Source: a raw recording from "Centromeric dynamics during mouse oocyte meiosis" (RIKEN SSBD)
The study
The collection consists of confocal time-lapses of mouse oocytes in meiosis, made to follow SUMO, PIAS ligases, Sgo2 (shugoshin-2) and PP2A at centromeres, and to study centromeric cohesion.

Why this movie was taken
It is one of several recordings of oocytes expressing mNeonGreen-CENP-C, in Sgo2-/- and Sgo2+/+ genotypes; this one is Sgo2-/-. Left panel: fluorescence, with mNeonGreen-CENP-C in green (CENP-C targets kinetochores) and H2B-mCherry in magenta (chromosomes), as a maximum projection of 21 planes 1.2 µm apart, so depth is lost and objects at different heights can overlap. Right panel: transmitted light, middle plane only. Scale 0.068 µm per pixel, field about 30 µm. 300 frames about 1.81 min apart, 0 to 540.9 min; 31 are missing and black. The stage at the first frame is not recorded, and no treatment is stated. Whole-field jumps are probably the microscope re-centring. Images are smoothed (gamma 0.8), with fixed contrast per channel for this movie alone; bleaching is uncorrected.

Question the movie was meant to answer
The record states none; probably, how do chromosomes and their CENP-C-marked kinetochores behave over time during meiosis in an oocyte lacking Sgo2?

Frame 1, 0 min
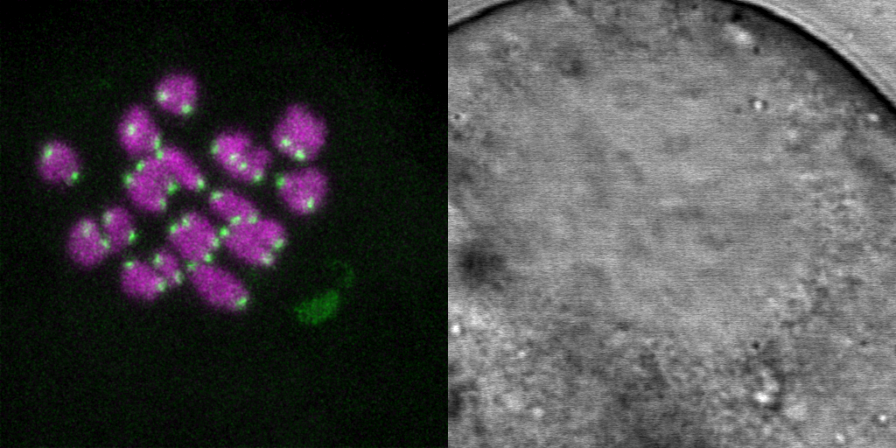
This is a mouse oocyte in meiosis I, the division that separates homologous chromosomes. A mouse oocyte carries 20 bivalents, each a pair of homologs linked by crossovers and by cohesin along the sister arms. CENP-C sits at the inner kinetochore, so it marks where each homolog will attach to microtubules. Normally the two sister kinetochores of a homolog act as one unit. At anaphase I, separase cleaves arm cohesin, while Sgo2 with PP2A keeps centromeric Rec8 cohesin uncleavable, holding sisters together until meiosis II. In other oocytes lacking Sgo2, Rec8 vanishes from arms and centromeres together at anaphase I onset (PMC8629431). The movie can show whether chromosomes here congress and divide, and when sister kinetochores part.

The oocyte is already in prometaphase I, and probably not at its very start. The H2B-labelled chromosomes are compact, with no nuclear envelope or nucleolus evident, but are spread over about 20 µm with no plate. Bivalents with two clear CENP-C foci hold them at opposite ends on nearly parallel oblique axes, as if homologous kinetochores already pull along one spindle axis; microtubules are unlabelled, and overlap in the projection prevents a full count. A diffuse CENP-C-channel patch without DNA lies just beyond the chromosomes on that same axis, so it is not a kinetochore and could mark a pole region.

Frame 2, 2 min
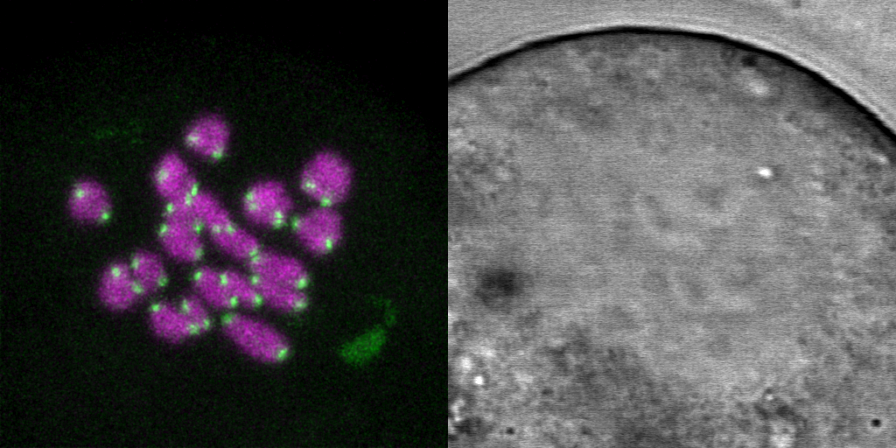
The bivalents shift individually, without congressing, but keep the common axis along which their homologous kinetochores lie, as expected on a spindle that is already bipolar. A second, much fainter DNA-free patch in the CENP-C channel now appears on the other side of the chromosomes, about 23 µm from the bright one and on a line parallel to the CENP-C axes. Two such patches flanking the group fit pole regions, though no pole or microtubule marker proves it.

Most of the displacement is the whole oocyte shifting with its cortex, probably re-centring. Relative to their neighbours, one elongated central bivalent has moved about 2 µm, coming to lie almost end to end with another, while two overlapping bivalents have collapsed into one rounded profile, so at least one has turned or slid over the other. Microtubule and motor forces probably drive this.

No homologs have separated: CENP-C foci still sit at opposite ends of many compact bivalents. Some foci now look double. In the overlapped pair these are probably kinetochores of two different bivalents; one double focus on a peripheral bivalent could be closely spaced sisters. Neither shows that losing Sgo2 has released sister cohesion.

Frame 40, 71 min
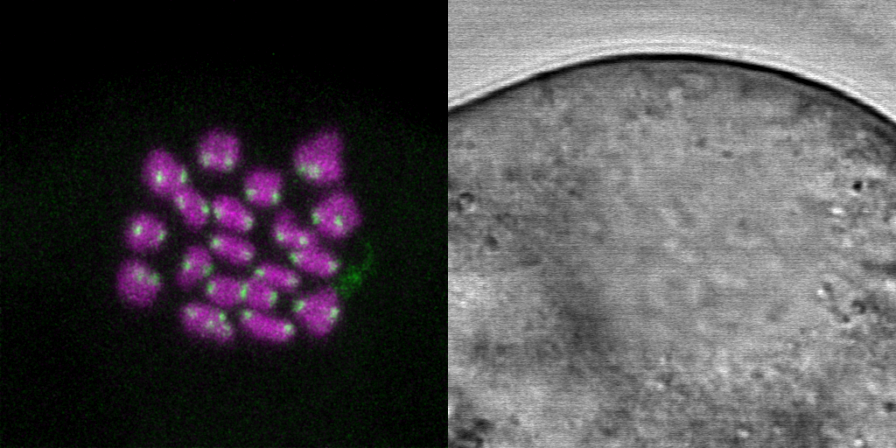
The bivalents sort themselves on a spindle that turns as a unit, but they have not congressed into a clear plate. The chained, overlapping bivalents mostly resolve by about 36 min. By 71 min roughly 19 or 20 chromosome bodies stand apart, close to the 20 bivalents expected, in a slightly tighter group, about 16 µm across instead of 19.

The bivalents keep one CENP-C axis throughout. It stays oblique, drifting by about 15-20°, until about 54 min, then swings roughly 40° the other way by 71 min, which suggests that the spindle or the whole oocyte rotates while opposing forces act on homologous kinetochores. Without labelled microtubules, bi-orientation remains an inference. The faint second DNA-free patch stays opposite the bright one in many frames until about 29 min, some 19-23 µm away, which fits two pole regions. The spread-out group could be the prometaphase belt described in other mouse oocytes, seen obliquely (phases reviewed in PMC3816256).

Paired CENP-C foci persist on most bodies, so homologs remain joined without Sgo2, as expected before anaphase I. The bright DNA-free patch has dimmed and lies nearer the chromosomes, perhaps because that pole has tilted away.

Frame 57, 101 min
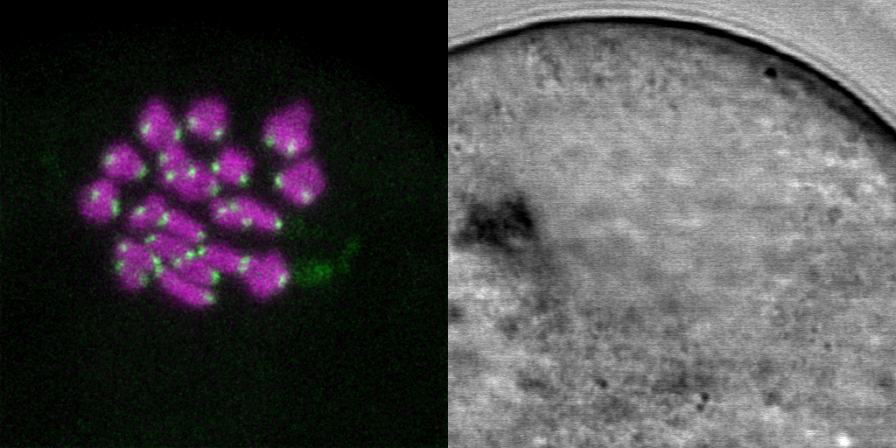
The spindle turns part of the way back, by about 20°, carrying its bivalents with it, and both of its probable pole regions come into view. The DNA-free patch in the CENP-C channel grows more conspicuous beside the chromosomes, and a much fainter signal is again visible on the opposite side, clearest at 90-98 min. At 96 min the two are about 22 µm apart, on a line parallel to the CENP-C axes of many bivalents, as in the first half hour. That they stay aligned with the kinetochores while the axis swings supports the pole reading, but without a pole marker it is still a guess, and the faint patch barely exceeds background.

On several bivalents, including outer ones, CENP-C foci shift toward opposite chromatin edges, as expected if homologous kinetochores are pulled apart while crossovers and arm cohesion resist. Tilt into the image plane could look the same.

Congression is not evident. The group remains about 17 µm wide, and central bivalents overlap again by 90 min, perhaps because the spindle has turned. No homologs have separated, and the crowded foci cannot show whether sisters have.

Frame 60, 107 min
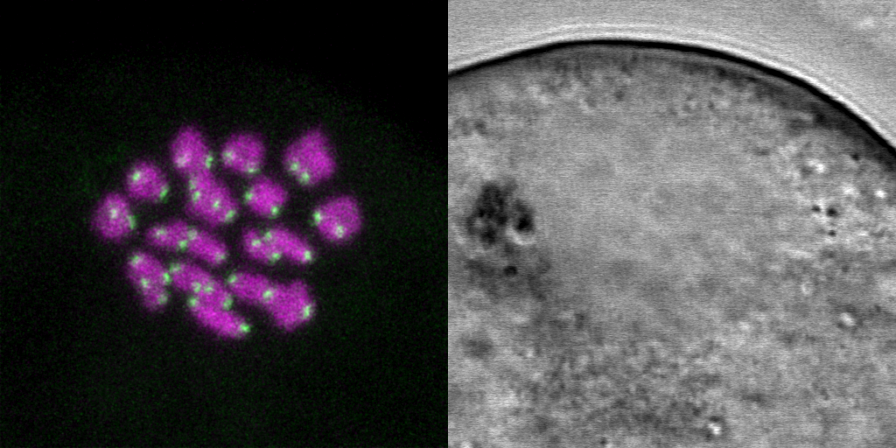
The bivalents keep sliding past one another along a shared axis, still in prometaphase I with no plate. The most crowded cluster has largely opened by 103 min, leaving gaps between bivalents that had overlapped, while the whole group spreads from about 17 to 18 µm across. A small turn or tilt of the spindle could explain this as well as true separation. In the upper central pair, the inner CENP-C foci meet at 103 min and then overlap along the chromatin, so two neighbours have probably slid about a micrometre relative to each other, as microtubule forces on individual kinetochores would produce.

Most bivalents keep foci at opposite ends on similar oblique axes, so homologs remain linked. The upper outer bivalent farthest from the dark granule cluster carries both foci on one side, suggesting tilt or incomplete bi-orientation.

The bright DNA-free patch persists to 105 min but is missing at 107. The oocyte's visible granules also change then, so the patch may simply have left the imaged depth; dispersal remains possible, and this does not settle whether it marks a pole.

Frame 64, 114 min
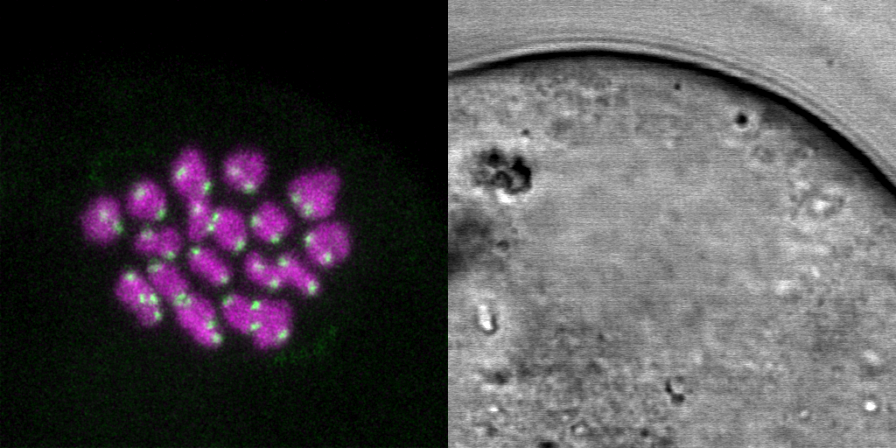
The oocyte remains in prometaphase I, with bivalents still shuttling along the spindle instead of settling into a plate. The movement reverses: the overlapping upper central pair draws apart until its inner CENP-C foci meet at 112 min, while the end-to-end pair near the lower edge slides together between 112 and 114 min, its inner foci passing to lie about 1.5 µm apart. Because these inner foci probably belong to neighbouring bivalents, this is probably microtubule-driven sliding, not loss of sister cohesion. Homologs still look joined.

By 114 min, faint DNA-free patches in the CENP-C channel flank the chromosomes on opposite sides, about 18 µm apart, on a line roughly parallel to many kinetochore axes. This strengthens the pole-region guess and makes true dispersal of the first patch less likely. If they do mark poles, the bivalents still occupy much of the pole-to-pole distance, so congression is far from complete, though a tilted spindle could exaggerate that spread. The upper outer bivalent still carries both foci on one side.

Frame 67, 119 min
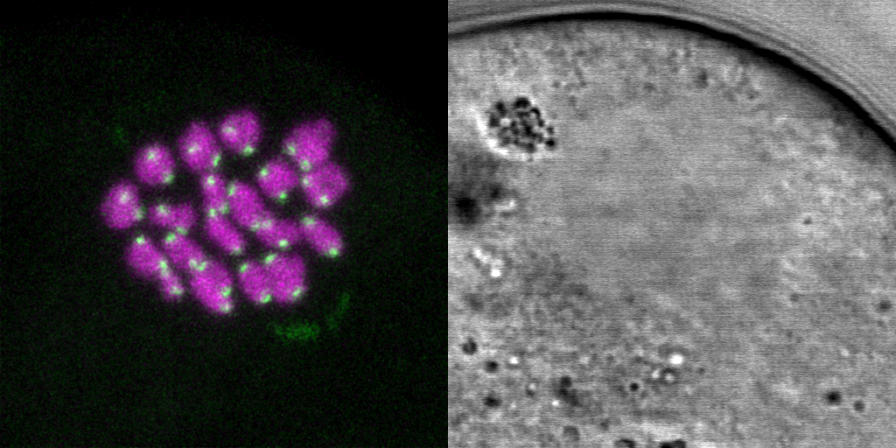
Some bivalents are moving into register along the spindle, although there is still no plate. The lower pair, which had overlapped partly end to end, slides until by 118-119 min its members lie side by side, with matching kinetochores level and CENP-C axes roughly parallel. That is how two bi-oriented bivalents should look as they congress, though tilt could contribute. Elsewhere the joined pair near the lower outer edge parts, and its inner member reaches a central bivalent, so shuttling continues. No homologs have separated.

The DNA-free patch at the lower end forms a curved band facing the chromosomes, like a broad, acentriolar pole cap, supporting the pole guess. Its brightness alternates with focus, so does not show assembly or loss.

My reading of the upper outer bivalent needs correcting: its one-sided foci lie along the shared axis, as do its neighbour's, so both may be bi-oriented, with their bulk chromatin pushed outward from the spindle.

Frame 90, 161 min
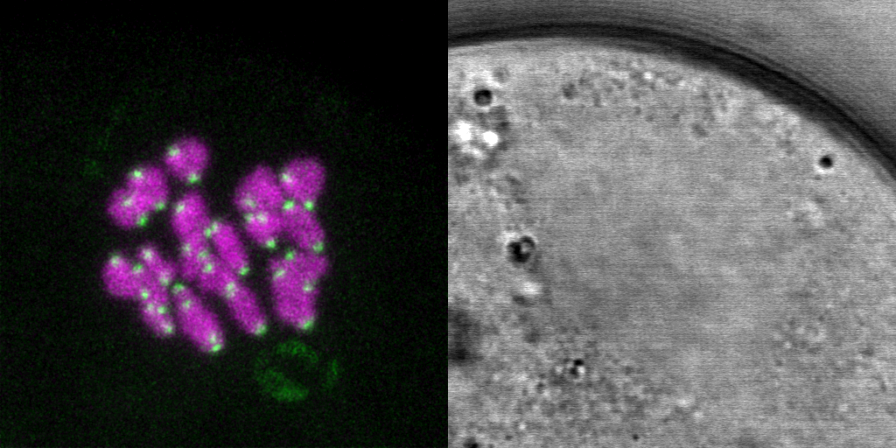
The bivalents are still in prometaphase I, but they now line up in files along the spindle axis, as expected when each homolog's kinetochores are pulled toward opposite poles. The axis itself turns: the line joining the two DNA-free patches swings by roughly 20°, and the bivalents turn with it. The lower pair that had come into register splits sideways between 134 and 141 min, and its members stay roughly level. Their CENP-C foci probably move from about 2.5-3 to 3.5 µm apart, so tension on the crossover-linked homologs may be rising, though less tilt would look similar. Chromosome-free lanes open between the files, perhaps where microtubule bundles run.

Congression has not followed: the bivalents still span about 14-15 µm along the axis. The outermost upper bivalent stands clear of its neighbours at 141 min, then lies closer again. No homologs separate, and early sister release cannot be judged.

The lower DNA-free patch, which I likened to a cap, appears ring-like from about 130 min. A ring of pole material seen obliquely could explain this, but its identity remains unproven.

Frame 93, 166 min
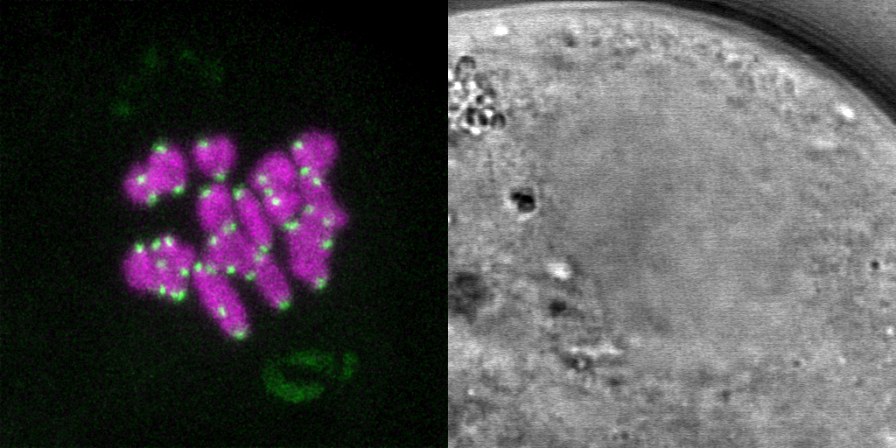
The bivalents are coming into register locally, though the oocyte still has no plate and remains in prometaphase I. In the lower outer cluster, at least three bivalents that were staggered at 161-163 min gather side by side, with the last and fastest step between 165 and 166 min. Their CENP-C foci now form two roughly level rows facing opposite poles, and the cluster shortens from about 5 to under 4 µm along the axis. Balanced pulling on bi-oriented homologs would do this, though tilt could help. Elsewhere, one inner upper pair parts and overlaps again, so shuttling continues.

In the lowest chromatin body, two foci at the poleward end go from merged to about 2 µm apart. Because the focus pair at its other end shifts in the same direction, two overlapping bivalents probably slid past each other; this is not good evidence for sister release.

The upper DNA-free patch now appears as a broken arc opposite the lower ring, about 22 µm away, supporting the pole guess.

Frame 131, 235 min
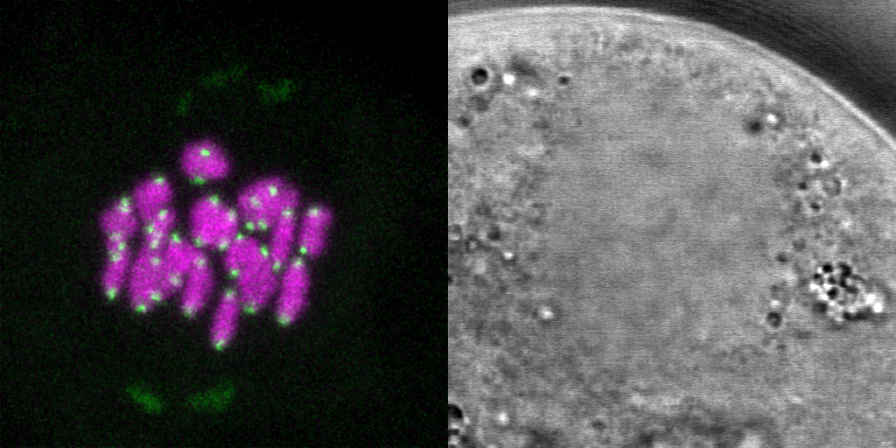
The spindle has probably turned as a unit, still in prometaphase I. Between 166 and 235 min the line joining the two DNA-free patches swings by roughly 40°, mostly before 190 min, and the CENP-C axes of most bivalents swing with it. This joint turn strengthens the pole guess, though rotation of the whole oocyte could also produce it. The patches vary between about 19 and 24 µm apart, widest near 172-179 min and closest near 223-233 min, probably as the spindle tilts, and each now breaks into separate pieces, as a broad, fragmented acentriolar pole might look from the side. A granule-poor zone surrounds the bivalents, consistent with a wide spindle.

More bivalents now lie parallel with CENP-C at opposite ends, yet no plate forms. The group tightens slightly to about 13 µm along the axis at 212 min, then returns to about 14 µm as one bivalent stands off toward each pole. Balanced positioning therefore remains incomplete or temporary. Homologs stay joined, and the crowded double foci still give no secure evidence of sister separation.

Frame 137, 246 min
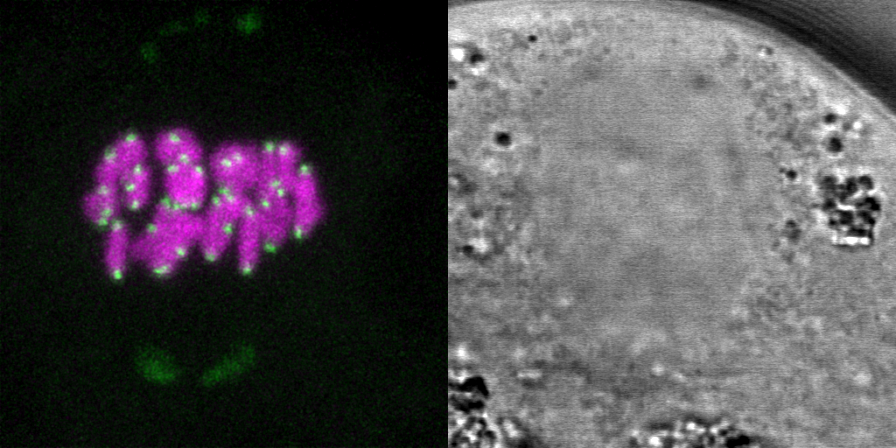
The bivalents draw together along the spindle, though they still form a thick, uneven belt with no metaphase plate. Between 235 and 246 min their spread along the spindle axis falls steadily from about 14 to 10 µm, while the group stays about 16 µm across. The bivalent nearest the upper pole joins its neighbours first, by about 242 min; the one nearest the lower pole then draws in. Attached kinetochores and motors pushing on chromosome arms probably drive this.

The suspected pole patches separate from about 21 to 23 µm by 237-239 min, through spindle elongation or reduced tilt. Less tilt would also make an obliquely viewed belt look thinner, so it could explain part of the early compaction. The patch distance then holds near 23 µm while the belt loses a further 3 µm, so most of this gathering is probably real congression.

Two staggered tiers of bivalents remain, so alignment is incomplete. Homologs remain joined: lacking Sgo2 has not prevented this gathering, and crowded CENP-C foci still give no secure evidence of sister release.

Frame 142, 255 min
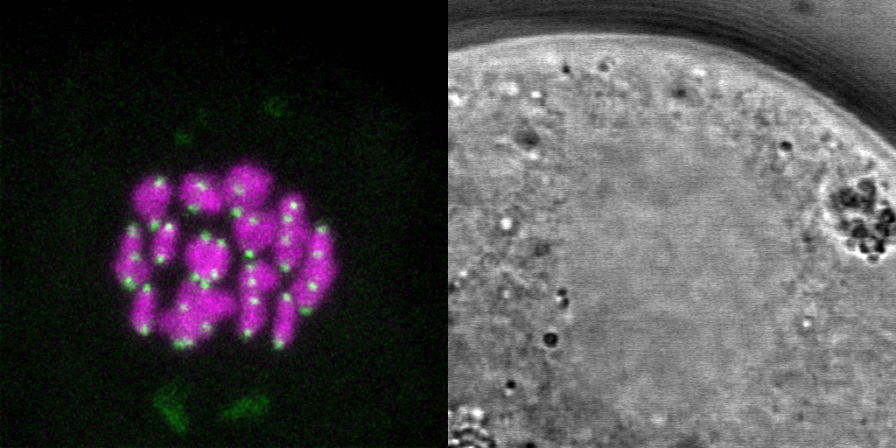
The spindle probably tilts out of the image plane, so the bivalents now appear as the open, ring-like belt of prometaphase I. Their spread along the axis rises from about 10 to 13 µm while the suspected pole patches close from about 23 to 19-20 µm. Both change fastest between 246 and 248 min, as tilt would produce, and neighbours mostly keep their order. The belt then spreads about another micrometre while the poles stay put and the lowest bivalent stands off again, so some of the register just gained is probably lost too.

In this view most bivalents surround one central, rounded body. The upper ones look round with CENP-C over their chromatin, the lower ones long with foci at their ends, as if the two groups follow curved fibres on opposite faces of a barrel-shaped spindle.

Homologs stay joined. The central body carries two or more foci per end, about 1 µm apart, but could be two overlapping bivalents, so sister release remains undecided.

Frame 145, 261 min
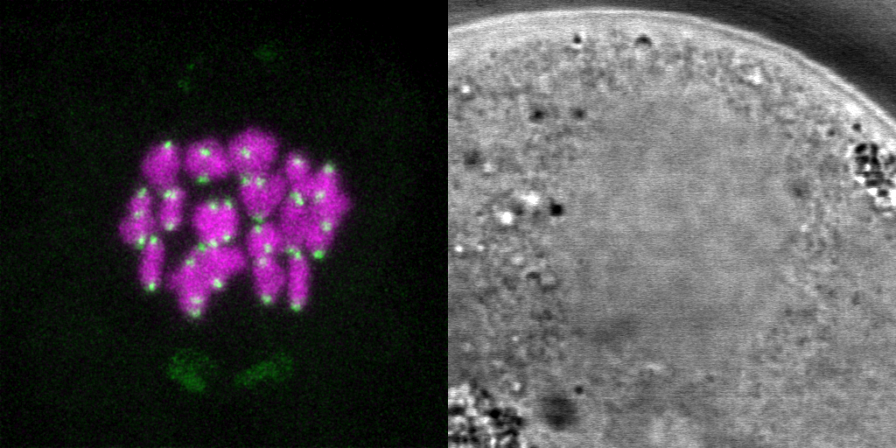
The bivalents are still shuttling within the prometaphase I belt, and neighbours slide in opposite directions. At the edge nearest the large granule cluster, the outermost bivalent shifts about 1-1.5 µm toward the upper pole relative to its inner neighbour. That neighbour meanwhile drops about 2 µm, closing the lane between them by 259-261 min. In the lower central stack, two overlapping bivalents draw out almost end to end by 259 min. Such individual, opposed moves suggest uneven pulling on separate kinetochores, not one spindle movement. The group still spans about 13 by 16 µm, with the suspected poles about 20-21 µm apart, so net congression has not advanced.

Two new close CENP-C doublets could pass for separated sisters, but each arises as one bivalent's kinetochore slides up against a neighbour's, so neither shows sister release. The central body keeps its paired foci level, about 1 µm apart; its width, nearly twice that of slim bivalents, slightly favours two side by side. Homologs remain joined.

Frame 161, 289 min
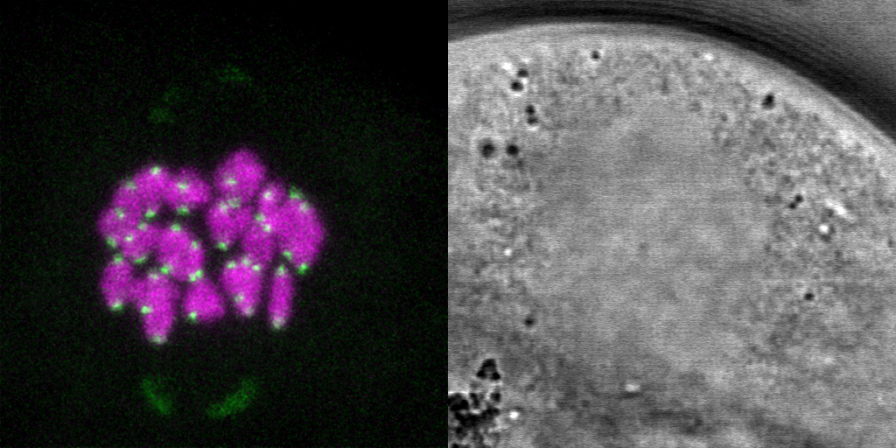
The oocyte remains in prometaphase I, and its bivalents are exchanging places within the belt without net congression. They still span about 13 by 15-16 µm, with the suspected poles about 21 µm apart, so these local moves are not simply spindle tilt. The lower central pair, nearly end to end at 261 min, slides together mostly by 266 min, and by 280 min its upper kinetochores are almost level. The slim bivalent beside it slips about 1 µm poleward at 266 min and is back by 275 min, as expected if opposing forces correct its position. Toward the other edge, two overlapping bivalents part, opening a clear gap by 284-289 min.

The central body's CENP-C foci spread from about 1.1 to 1.8 µm apart at both ends while the chromatin broadens. This strengthens the view that it is two neighbouring bivalents, although sister separation at both ends is not formally excluded. Homologs otherwise remain joined, with no sign of anaphase or secure sister release.

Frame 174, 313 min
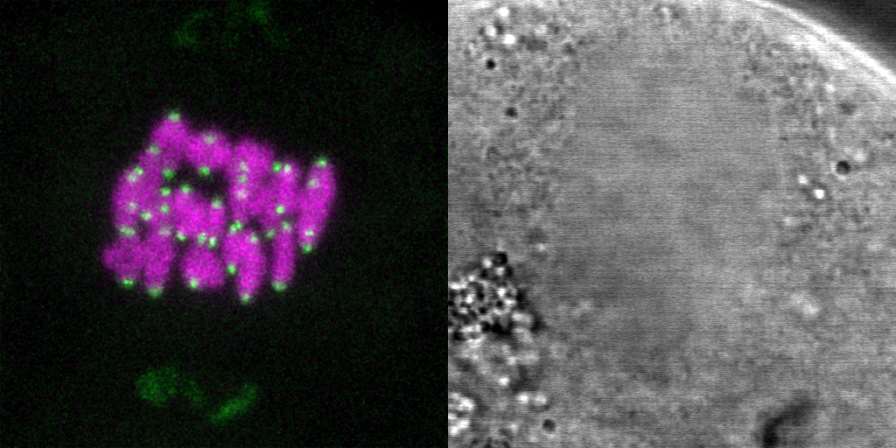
The spindle probably swings back toward the image plane, while the bivalents inside it come partly into register. The suspected pole patches stay about 21 µm apart until 306 min, then move to about 25 µm by 313. One slim lower bivalent's CENP-C foci spread from about 3 to 4 µm over the same minutes, and the opening in the belt shrinks. Reduced tilt explains all three; true spindle elongation with stretched bivalents could add to it, since this is the widest pole distance so far.

Real shuttling continues. The bivalent that protruded toward the lower pole draws back about 1 µm between 293 and 297 min and stays, so the lower kinetochores end nearly level. Along the upper edge, another bivalent slips about 1 µm poleward between 309 and 313. The belt still spans about 13 µm, so a plate has not formed.

The central body now looks more like two neighbouring bivalents. Homologs remain joined, and small CENP-C doublets do not establish sister release.

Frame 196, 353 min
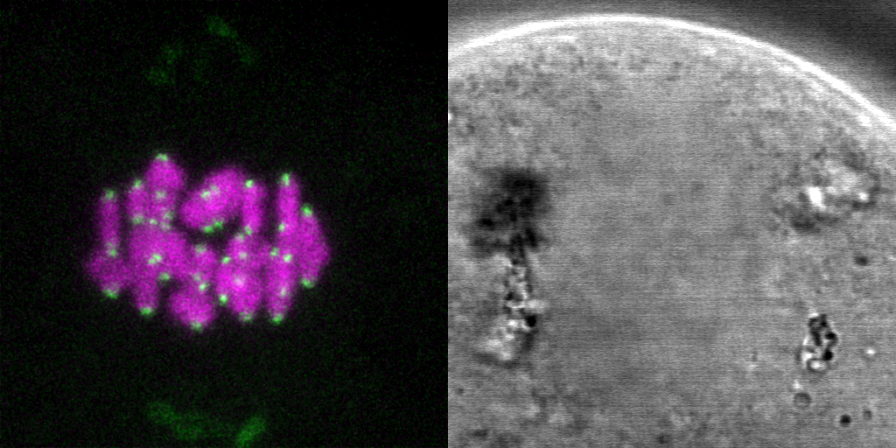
The oocyte remains in prometaphase I: its bivalents align more closely with the spindle axis but do not settle into a plate. The suspected poles stay about 25-26 µm apart while the belt goes from about 13 to 12 µm long, so congression gains little. One lower bivalent near the edge slides about 2 µm beyond its neighbours toward its pole by 326 min, is level again by 333, and probably makes a smaller excursion around 346. This repeated recovery suggests opposing kinetochore and chromosome-arm forces that still pull it back.

At the opposite edge, a body carrying four CENP-C foci resolves into two slim, parallel bivalents by 340 min. The doublets at its ends at 326 min were therefore most likely kinetochores of two aligned bivalents, not released sisters. An upper central body lies obliquely by 353 min, through turning or overlap.

The upper suspected pole appears close beneath the cortex, but the chromosomes show no clear net approach. No homologs separate, so Sgo2's role at anaphase remains untested.

